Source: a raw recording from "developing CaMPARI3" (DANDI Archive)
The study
CaMPARI is a fluorescent calcium sensor that violet light converts permanently from green to red while calcium is high. It also dims reversibly on binding calcium, opposite in sign to GCaMP. The study expressed CaMPARI1 and candidate variants in mice with viral vectors and compared them by two-photon imaging of living visual cortex.

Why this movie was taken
It is one of many recordings for comparing variants. Mouse phpV7-7 (P60) expresses CaMPARI1 variant 7 after retro-orbital injection of a PHP.N-capsid virus. Imaging at 950 nm, 130 µm deep by the recording's name, during visual stimulation; its type and timing are not stored. Left: fluorescence, fixed contrast. Right: same area, fall below each pixel's 85th percentile in the clip, in noise units (1 black, 10 white), so dimming appears white; faint flickering mottle is noise, and movement, bleaching, stray light or vessel shadows can also show. Clip 0 to 59.6 s, 150 frames, 0.4 s each (12 raw frames averaged, 30 Hz), smoothed in time and space. A 172x172 px crop of a 512x512 field, enlarged 2-fold; crop and excerpt were placed using the authors' traces, not at random. No motion or bleaching correction stated. Scale not recorded; orientation may be rotated or mirrored.

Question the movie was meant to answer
Does the sensor's fluorescence change during the recording and, if so, where, when and for how long, and can it be told from noise or movement?

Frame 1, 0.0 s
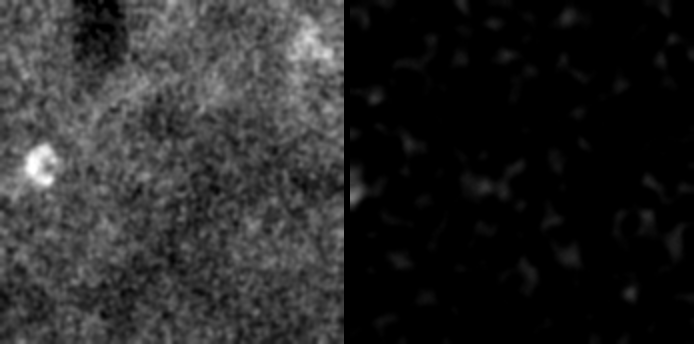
This is layer 2/3, probably, of a living mouse's visual cortex, where neurons carry CaMPARI1 variant 7 in a dense neuropil of axons and dendrites. When a neuron fires, calcium enters through voltage-gated channels, binds the sensor and dims it, and fluorescence recovers as pumps and exchangers clear the calcium. Activity should therefore appear as a transient fall in fluorescence, rising in the right-hand map. Permanent conversion needs violet light, and none is mentioned here, so the recording tests reversible dimming while visual input may drive some of these cells.

One cell stands out as a bright ring around a darker centre, as expected for a soma with sensor in its cytoplasm and little in its nucleus. Its brightness could reflect strong expression as much as low calcium. The surrounding neuropil glows weakly and evenly, with a brighter diffuse patch in one corner, and the dark gap is probably a blood vessel, whose plasma and red cells carry no sensor.

The tissue looks largely at baseline: the ring cell shows no clear dimming. Only a small spot beside it, at the crop's edge, stands modestly above the mottle; it could be a calcium response in a neighbouring process, or noise or movement. One frame cannot decide.

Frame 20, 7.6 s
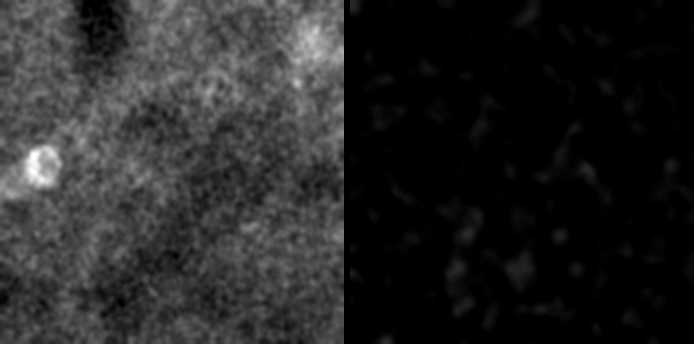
The ring cell stays at baseline: its cytoplasm remains bright for the whole 7.6 s and its outline never lights up in the dimming map, so no calcium rise large enough for the sensor to report has occurred there. Firing of a spike or two could still go undetected.

The structure beside it at the crop's edge, a dendrite or part of another soma, brightens over about the first four seconds, roughly doubling its excess over the surrounding neuropil, then slips back slightly by 6.4 s without returning to its opening level. Its spot in the map is mostly gone within two seconds. With this inverse sensor, that fits the tail of a calcium transient that began before the clip, as pumps and exchangers cleared calcium and the sensor recovered. Neither the ring cell nor the tissue shifts sideways by more than a few percent of a soma's width, so lateral movement is not the cause. A small focus change remains possible.

Elsewhere the neuropil shows only faint, changing patches, giving no sign of a shared response to visual input.

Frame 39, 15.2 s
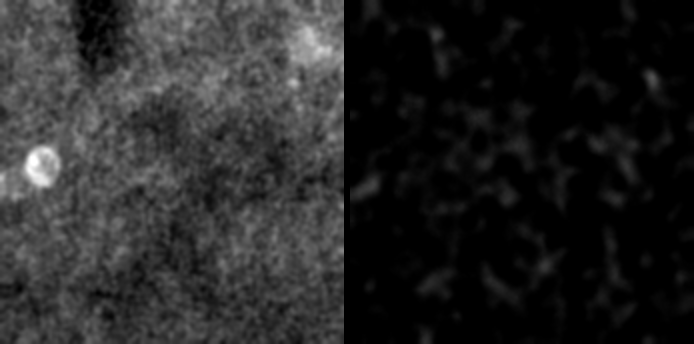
The ring cell shows no calcium response through 15.2 s: its cytoplasm stays bright and its outline never appears in the dimming map, so it is probably quiet or firing too little for the sensor to report.

The neighbouring structure at the crop's edge holds its brightness until about 14 s, then dims by 15.2 s, bringing back a modest spot in the map. With this inverse sensor, that could be the onset of a calcium rise in a dendrite or adjacent soma. The fall is only a few times the chance variation expected for an area that size, so it is a weak candidate. The ring looks rounder and its centre less dark at the same moment, but that change is no larger than the flicker expected from noise, and neither the cell nor the tissue moves sideways measurably. It is therefore poor evidence for a change of focus, although a small one cannot be excluded.

The neuropil's mottle becomes more widespread because fluorescence across the field sinks by about 1% between 12 and 15 s. A weak shared calcium rise, a change in light or bleaching could each do this.

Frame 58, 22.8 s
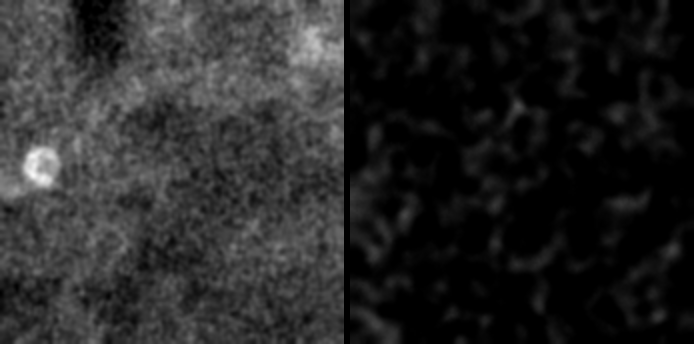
The whole field loses about 2% of its fluorescence late in this interval, after a quiet spell. From 16.4 to 19.2 s the dimming map is nearly empty, so most of the tissue sits near its brightest level; the mean then falls from 19.6 s and bottoms near 22.4 s, and faint map patches become widespread. The fall is similar in every sector of the field and takes in the far corner's glow. A shared calcium rise in axons and dendrites, perhaps visually driven, could do this, but so could bleaching, a change in light or more blood in overlying vessels. The individual patches are weak and keep changing shape, so no local response is established.

The ring cell still shows no convincing calcium response: its cytoplasm stays bright and its outline stays out of the map. The neighbouring structure recovers by 16.8 s, so its dip at 15.2 s was not the start of a sustained response. It then fades from about 18 s, is low by 20.0 to 20.4 s with a spot in the map, and regains only part of that loss by 22.8 s. Repeated or prolonged calcium entry could explain this; the tissue does not move sideways enough to do so.

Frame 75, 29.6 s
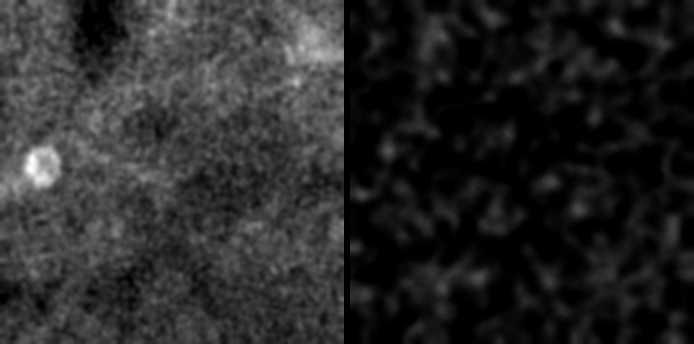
The structure beside the ring cell gives its clearest candidate calcium response so far. It has been below its usual brightness since about 20 s, is dimmest at 24.0 to 24.4 s, when a compact spot over it stands out in the map, and recovers through 25.2 s to near its usual level by 26.0 s. At its lowest it has lost about half its excess over the neuropil since 16.8 s, well beyond chance variation. This fits calcium entering a dendrite or adjacent soma and being cleared over about two seconds. The ring cell stays bright, so the drop is local, and the tissue holds its place to within a few percent of a soma's width, far too little to darken the structure this much. A focus change is harder to exclude, and a repeat is needed.

Between 28.8 and 29.6 s the field falls again, by about 1%, and weak dimming spreads across the map. It is similar in all sectors, so a shared calcium rise, a light change or blood absorption are all possible. The structure beside the ring cell fades faster than the field at the same time, losing about a quarter of its excess. The small spot on the ring's rim does not trace the soma and may be noise.

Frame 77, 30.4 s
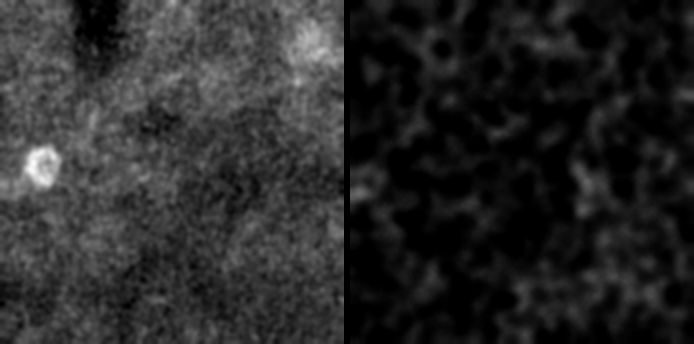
The structure beside the ring cell keeps losing fluorescence. Having started to fade at about 29.2 s, it has lost over a third of its excess over the neuropil by 30.4 s and is nearly as dim as at 24.0 s, with a spot over it in the map. That makes this the onset of a possible second calcium response in a dendrite or adjacent soma. The ring cell's cytoplasm stays bright, and the spot on its rim disappears from the map, so that was not the start of a somatic response. Nothing moves sideways measurably.

The field as a whole reaches its lowest level of the clip so far at 30.0 s and stays there, about 3% below the start, which is why mottle covers much of the map. On the far side, a small spot present at 29.6 s extends into a short strand by 30.4 s. Calcium entering a stretch of dendrite or a cluster of axons could do this. However, the local fall there is within chance variation, and smoothing in time makes neighbouring frames alike.

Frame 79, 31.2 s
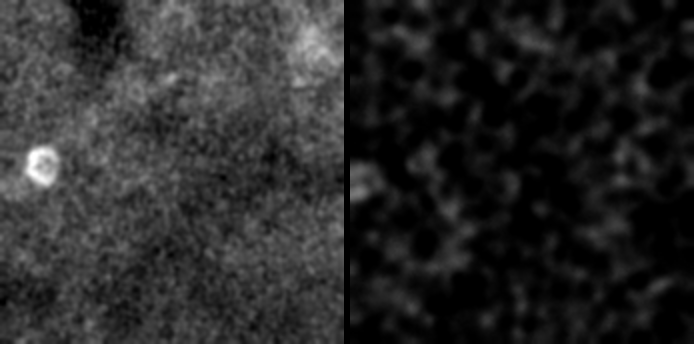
The structure beside the ring cell continues its second decline, making this a second candidate calcium response after the one at 24.0 s. Its spot in the dimming map broadens by 30.8 s and grows into a larger, two-lobed patch by 31.2 s, while the structure itself sinks slightly further toward the surrounding neuropil. Most of the fall came earlier, between 28.8 and 30.0 s, so the process has already lasted about two seconds. Calcium entering a dendrite or adjacent soma, and staying high, would do this. The ring cell keeps its bright cytoplasm and in fact brightens slightly, so general darkening does not explain it. Neither the cell nor the tissue shifts sideways by more than a few percent of a soma's width, too little for this loss at the crop's edge. A focus change affecting only this structure is less likely but not excluded.

The far strand of neuropil breaks up by 30.8 s and is gone by 31.2 s, while equally weak patches appear below the ring cell. Such short-lived, relocating dimming looks more like noise than a sustained dendritic response.

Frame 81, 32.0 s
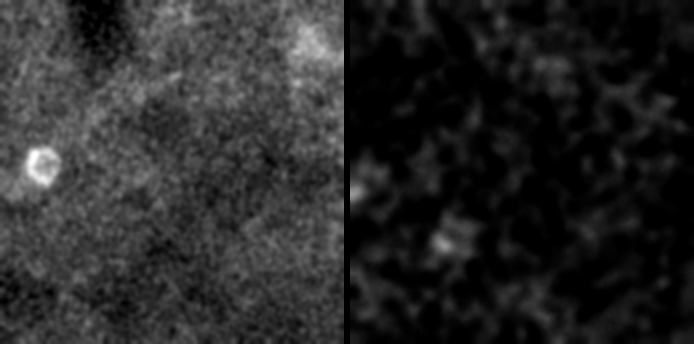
A small region of neuropil below and to one side of the ring cell may be starting a calcium response. At 31.2 s it holds only loose, weak patches; by 31.6 s a focus appears among them, and by 32.0 s they have drawn into a compact patch slightly wider than the ring cell, brightest on one side. Its fluorescence falls by about 7% from 30.4 s. Calcium entering a dim or out-of-focus soma, or a knot of dendrites and axons, could do this, although no cell outline is visible there. The ring cell stays bright and nothing moves sideways measurably, so displacement is unlikely. However, other cell-sized areas of neuropil have already dipped nearly as deeply by chance in this clip, and temporal smoothing links these frames, so the response needs to persist or recur.

The structure beside the ring cell reaches its lowest level yet at about 32.0 s, with half its excess over the neuropil lost since 28.8 s. Its two-lobed patch in the map narrows to an intense spot at the crop's edge, so calcium there is probably still high; there is no recovery so far.

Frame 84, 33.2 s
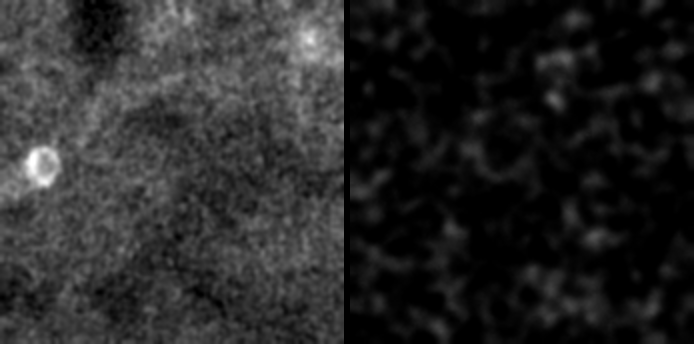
The neuropil region below the ring cell partly recovers from its brief dimming. At 32.4 s its patch opens into an incomplete ring around a darker middle, about the size of a cell body; by 32.8 s the ring weakens and only a remnant remains at 33.2 s. Fluorescence there fell within about a second and regained roughly half the loss by 32.8 s. A calcium transient in a dim soma could do this. The evidence is weak: no soma is visible in the fluorescence, and the dip is no deeper than several chance dips elsewhere in the neuropil. In another recording from this mouse, active cells were plainly visible and lost about half their brightness over many seconds, so this patch is not a typical response.

The structure beside the ring cell begins to recover after 32.4 s and has regained about half its loss by 33.2 s. Its second dip has therefore lasted about four seconds, from roughly 29.2 s, longer and deeper than the one at 24 s. That supports a second calcium response, since the tissue shows no sideways movement that could produce it. The ring cell itself still shows no response.

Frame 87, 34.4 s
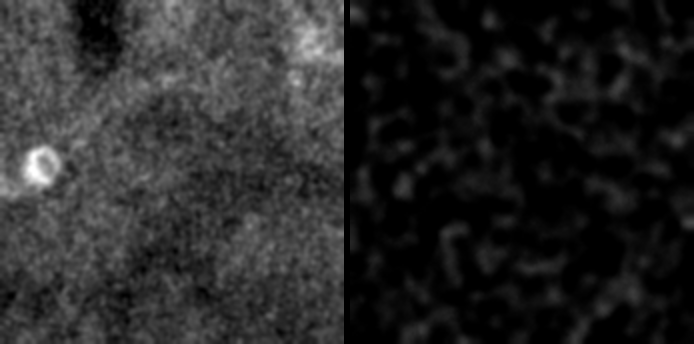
The field recovers only slightly, and no new calcium response appears. Its mean fluorescence rises a little from the low near 30 s but stays about 2% below the start of the clip. The patches in the far lower neuropil at 33.2 to 33.6 s break up by 34.4 s without settling into a cell-like shape, so they look like noise. Below the ring cell, the remnant of the possible somatic transient changes from a spot to a faint hooked strand, while fluorescence there stays only about half recovered. Slow calcium clearance could leave such a tail, but the strand does not trace a soma, and a shortfall this small lies within chance variation.

The ring cell keeps its bright cytoplasm and dark nucleus. A weak dimming spot touches only one side of its rim from 34.0 s, which fits noise better than calcium entry throughout the soma. Its neighbour regains most of its lost brightness by 33.6 to 34.0 s but stays somewhat below its level at 28.8 s, so clearance after the second candidate response is not quite complete. The vessel's dark gap looks longer, yet the tissue shows no measurable sideways shift.

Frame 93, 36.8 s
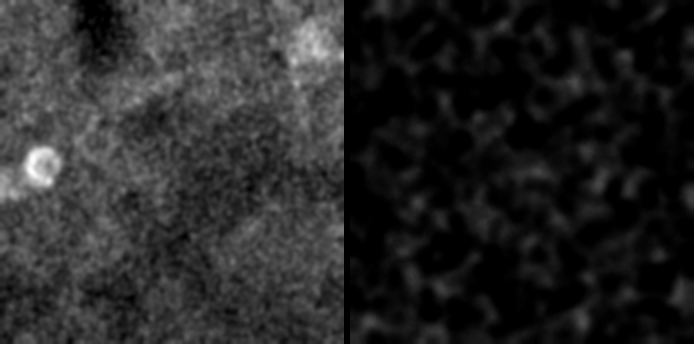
The structure beside the ring cell completes its recovery late and abruptly. It sags again between 34.4 and 36.0 s, losing part of what it had regained, then brightens sharply and by 36.8 s is as bright as at any time so far. With this inverse sensor, that could mean that calcium stayed somewhat raised after the second candidate response, or rose briefly again, before being cleared. No compact spot like those at 24 and 32 s marks the sag, so it is a weak event at most. The tissue shows no sideways movement large enough to cause it.

The ring cell keeps a bright cytoplasm and its outline stays out of the dimming map, so it is still silent or firing too little for this sensor to report. It looks rounder and its nucleus less dark by 36.4 to 36.8 s, but such changes are within its frame-to-frame noise.

The strand left after the possible somatic transient splits and breaks up by about 35.6 s, and fluorescence there is back near its usual level by 36.0 s. A weak arc in the central neuropil lasts from 35.6 to 36.8 s, but it barely exceeds the mottle and temporal smoothing could prolong it.

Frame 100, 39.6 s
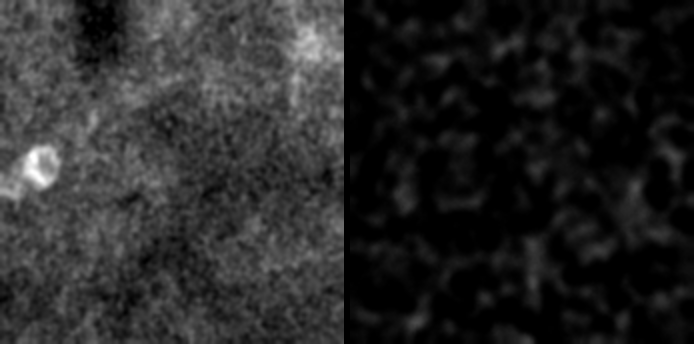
The structure beside the ring cell is brighter at 37.2 to 37.6 s than at any earlier moment, then settles back by 39.2 s while remaining bright, with no spot in the map. With this inverse sensor that argues for low calcium there, so there is still no third candidate response. The ring cell keeps bright cytoplasm and stays out of the dimming map, with no convincing response.

The weak central arc fades by 38.4 s, when the neuropil is at its quietest in this interval, so it was probably noise. A small spot in the neuropil between the vessel and the far corner is visible from 38.4 to 39.2 s and has blurred away by 39.6 s. Brief calcium entry into a dendrite or axon cluster is possible, but it is weak, and temporal smoothing could prolong a chance fluctuation.

A short, thin process stands out beside the ring cell, and the cell's rim looks uneven. That process lies where faint fibres can already be made out in earlier frames, and neither the cell nor the tissue shifts sideways measurably, so the change is as likely to be noise as movement.

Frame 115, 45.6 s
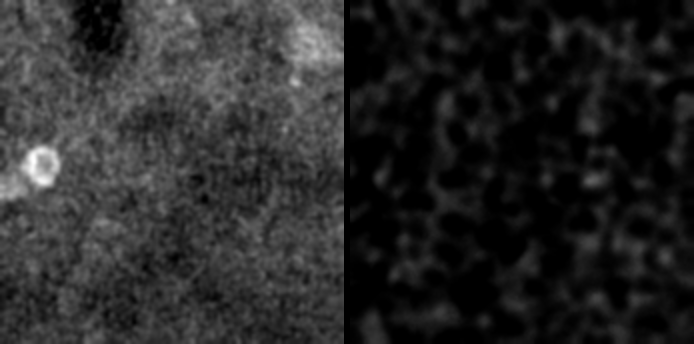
No cell gives a convincing calcium response through 45.6 s. The ring cell keeps its bright cytoplasm and stays out of the dimming map, so it remains silent or fires too little for this sensor to report. Its neighbour also stays bright, with no compact spot in the map. About 12 s have now passed since its second candidate response ended, so the two earlier dips, roughly 8 s apart, do not continue as a regular rhythm. Without stimulus timing, that neither supports nor excludes visual drive.

The neuropil is quietest near 41.6 to 42.0 s, when the field regains part of its earlier loss, and then its mean falls by about 1% to 45.6 s, with weak patches and a small spot in the central-to-far neuropil. The fall is spread across the field, so a weak shared calcium rise, a change in light or blood absorption could explain it. The tissue holds its place sideways to within a few percent of a soma's width, and the sharpening of the point below the far corner's glow is no more than noise would give, so movement has no clear support here.

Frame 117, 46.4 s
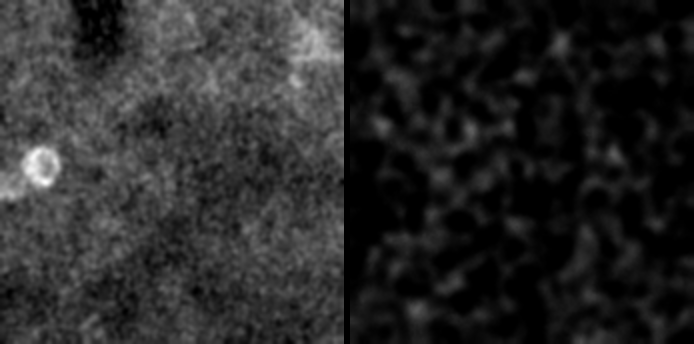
The neuropil's weak dimming continues without developing into a calcium response in any identifiable cell. The small central-to-far spot noted at 45.6 s persists at 46.0 s and is lost by 46.4 s, while equally faint patches gather between the ring cell and the central neuropil and a short strand forms farther away. A calcium rise in a particular dendrite or axon cluster should build and decay in one place. This dimming relocates within 0.8 s and barely exceeds the mottle, so noise is the likelier cause, though a weak, distributed neuropil signal cannot be excluded.

The ring cell keeps its bright cytoplasm and darker nucleus, and its outline stays out of the dimming map. Its neighbour also remains bright, so there is still no third candidate response. The vessel's gap barely changes and the point below the far corner's glow only softens slightly, so the shifting patches need no large movement to explain them.

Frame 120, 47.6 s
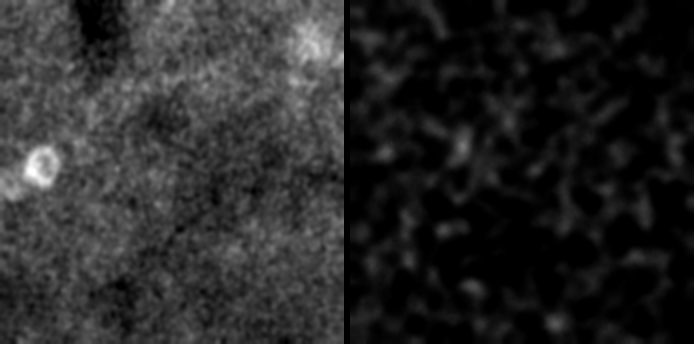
No identifiable cell gives a convincing calcium response, although the field is near its second-lowest level at 46.8 s, so faint mottle is still widespread. One small focus, about two cell-widths from the ring cell toward the central neuropil, takes shape by 46.8 s and lasts through 47.6 s, shifting by less than half a cell-width. Calcium entering a short dendrite or an axon cluster could do this, but fluorescence there falls no more than it does by chance elsewhere, no structure lies beneath it, and temporal smoothing could prolong a chance fluctuation. The far strand seen at 46.4 s has broken up, and the lower central neuropil has become quiet, so no shared response is building.

The ring cell's rim grows more angular, but its cytoplasm stays bright and out of the dimming map. The vessel's gap looks a little longer and the point below the far corner's glow blurs, yet the tissue shows no measurable sideways shift, so noise can account for these changes. The ring cell's neighbour looks slightly more diffuse without a matching spot, so this is not a third candidate response.

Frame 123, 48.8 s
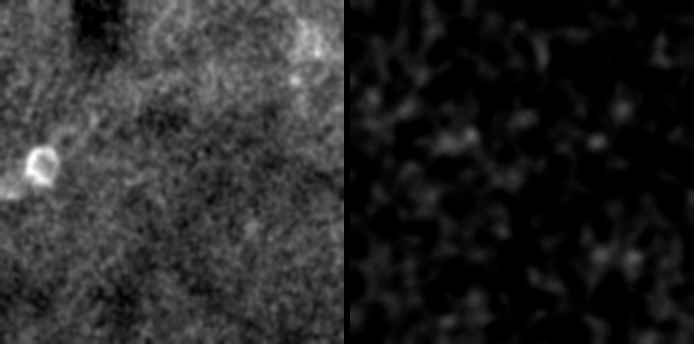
The small neuropil focus between the ring cell and the central neuropil lasts through 48.8 s, about two seconds in all, but it does not behave like a clear calcium response. It wanders by less than half a cell-width without strengthening and changes from an upright patch to a wedge, then to a sideways, two-lobed bar. Calcium moving through neighbouring dendrites or axons could alter its outline. However, no matching structure dims in the fluorescence, and the local fall is within chance variation, so smoothed noise would look similar.

By 48.4 s the point below the far corner's glow sharpens and a thin process stands out again beside the ring cell. Neither needs a change of focal plane: the point's brightness varies no more than noise allows, the process follows fibres faintly visible through much of the clip, and the tissue stays in place sideways. A weak pair of spots in the far lower neuropil arises at the same time and is not convincing either. The ring cell and its neighbour stay bright and out of the dimming map, giving no somatic response and no third candidate.

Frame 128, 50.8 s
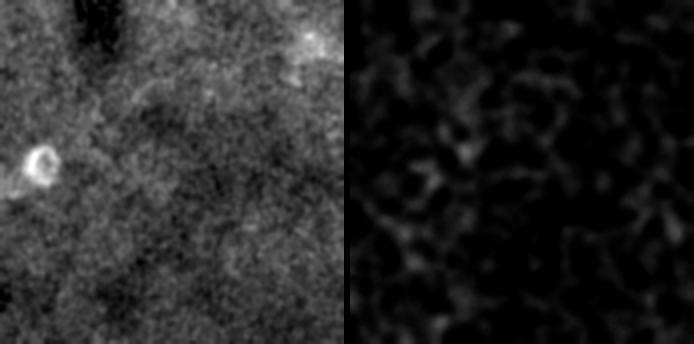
The neuropil focus between the ring cell and the central neuropil breaks up and then partly re-forms, without becoming a clear calcium response. Its two-lobed bar shrinks to a spot at 49.2 s and fragments by 50.0 s; a similarly weak wedge gathers at 50.4 to 50.8 s, less than half a cell-width away and close to where the focus stood at 47.6 s. Repeated calcium entry into one dendrite or axon cluster could recur like this. However, fluorescence there never falls below what chance produces elsewhere in the neuropil, so noise remains the simpler reading. The pair of spots in the far lower neuropil is also gone by 49.6 s, without recurring.

The ring cell stays bright, and a thickening on one side of its rim is within its usual flicker; a new weak patch at 50.8 s lies beside it, not on its outline. Its neighbour looks somewhat fainter by 50.8 s, but without the compact spot of its two earlier dips, so there is still no third candidate response. The tissue shows no measurable sideways movement.

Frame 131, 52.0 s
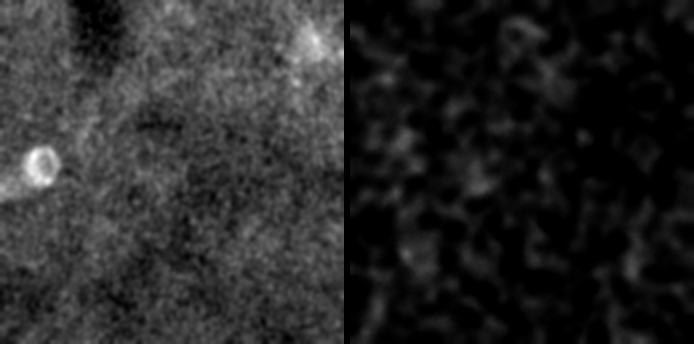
The neuropil dims weakly in shifting patches, but no identifiable cell gives a convincing calcium response. The wedge noted at 50.8 s fades by 51.6 s, and a new diffuse patch forms farther down by 52.0 s, relocating where calcium clearance should fade in place. One weak focus below the ring cell does hold its position from 50.8 to 52.0 s. It lies about a cell-width from the possible dim soma at 32 s, so it is not a repeat from the same cell, and it changes from the end of a strand to a curved arc and then a diffuse patch, without a lasting ring. Its fall in fluorescence is within chance variation.

The ring cell keeps bright cytoplasm, and its rim becomes more even; a weak patch skirts one side without tracing the soma. Its neighbour becomes brighter and broader by 52.0 s, so the faintness at 50.8 s was not the onset of a third candidate response. The vessel's gap softens and the far corner's glow spreads, but the tissue holds its place sideways, so these give no firm sign of movement.

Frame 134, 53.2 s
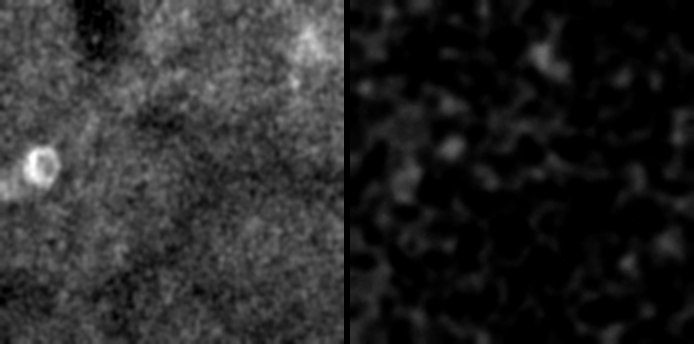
The neuropil's weak dimming rearranges again, and no identifiable cell shows a convincing calcium response. The patch between the vessel and the far corner is the best candidate: it gathers by 52.8 s as a nearby arc fades, and holds its place to 53.2 s. Local fluorescence falls there about as far as it did in the possible dim soma at 32 s, so calcium entering a dendrite, axon cluster or unseen soma could do this. That such a dip appears at a second, featureless site equally suggests that both may be chance. It lies more than a cell-width from the spot seen at 38 to 39 s, so it does not repeat that one. The focus below the ring cell fades within 0.4 to 0.8 s without forming a ring.

A weak spot beside the ring cell appears by 52.4 s, then broadens against the lower rim by 53.2 s. Calcium throughout the soma should dim the whole ring, yet its cytoplasm stays bright, so noise is likelier. Its neighbour narrows and fades slightly without a matching spot, so there is still no third candidate.

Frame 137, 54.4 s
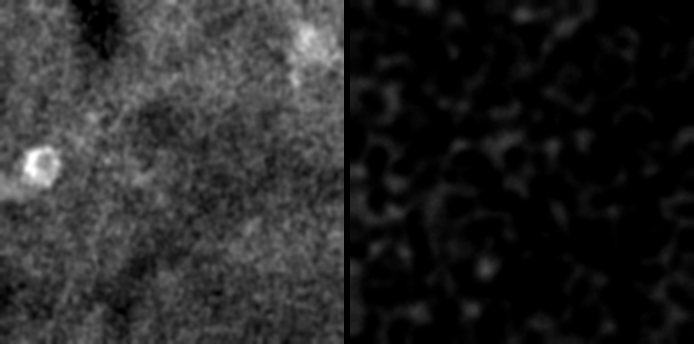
The neuropil brightens slightly, and no identifiable cell gives a convincing calcium response. The field still sits nearly 2% below its level at the start of the clip. The patch between the vessel and the far corner thins to a streak by 53.6 to 54.0 s and is almost gone by 54.4 s. A compact focus nearly two cell-widths from the ring cell, in roughly the area of the focus at 47 to 49 s, holds its place to 53.6 s, stretches by 54.0 s and nearly vanishes by 54.4 s. Both fade largely in place, as calcium clearance from a dendrite or axon cluster would allow, but smoothed noise could do the same, and no matching structure is visible beneath them.

The weak patch against the ring cell's lower rim also breaks up while its cytoplasm stays bright, supporting noise over somatic calcium. Its neighbour becomes fainter and more diffuse, reaching a brief low at about 54.0 s, well short of its two main dips; no compact spot marks it, so it is not a convincing third candidate. The vessel's gap looks narrower and slanted, but the tissue shows no measurable sideways movement. A small new spot in the lower neuropil is too recent to judge.

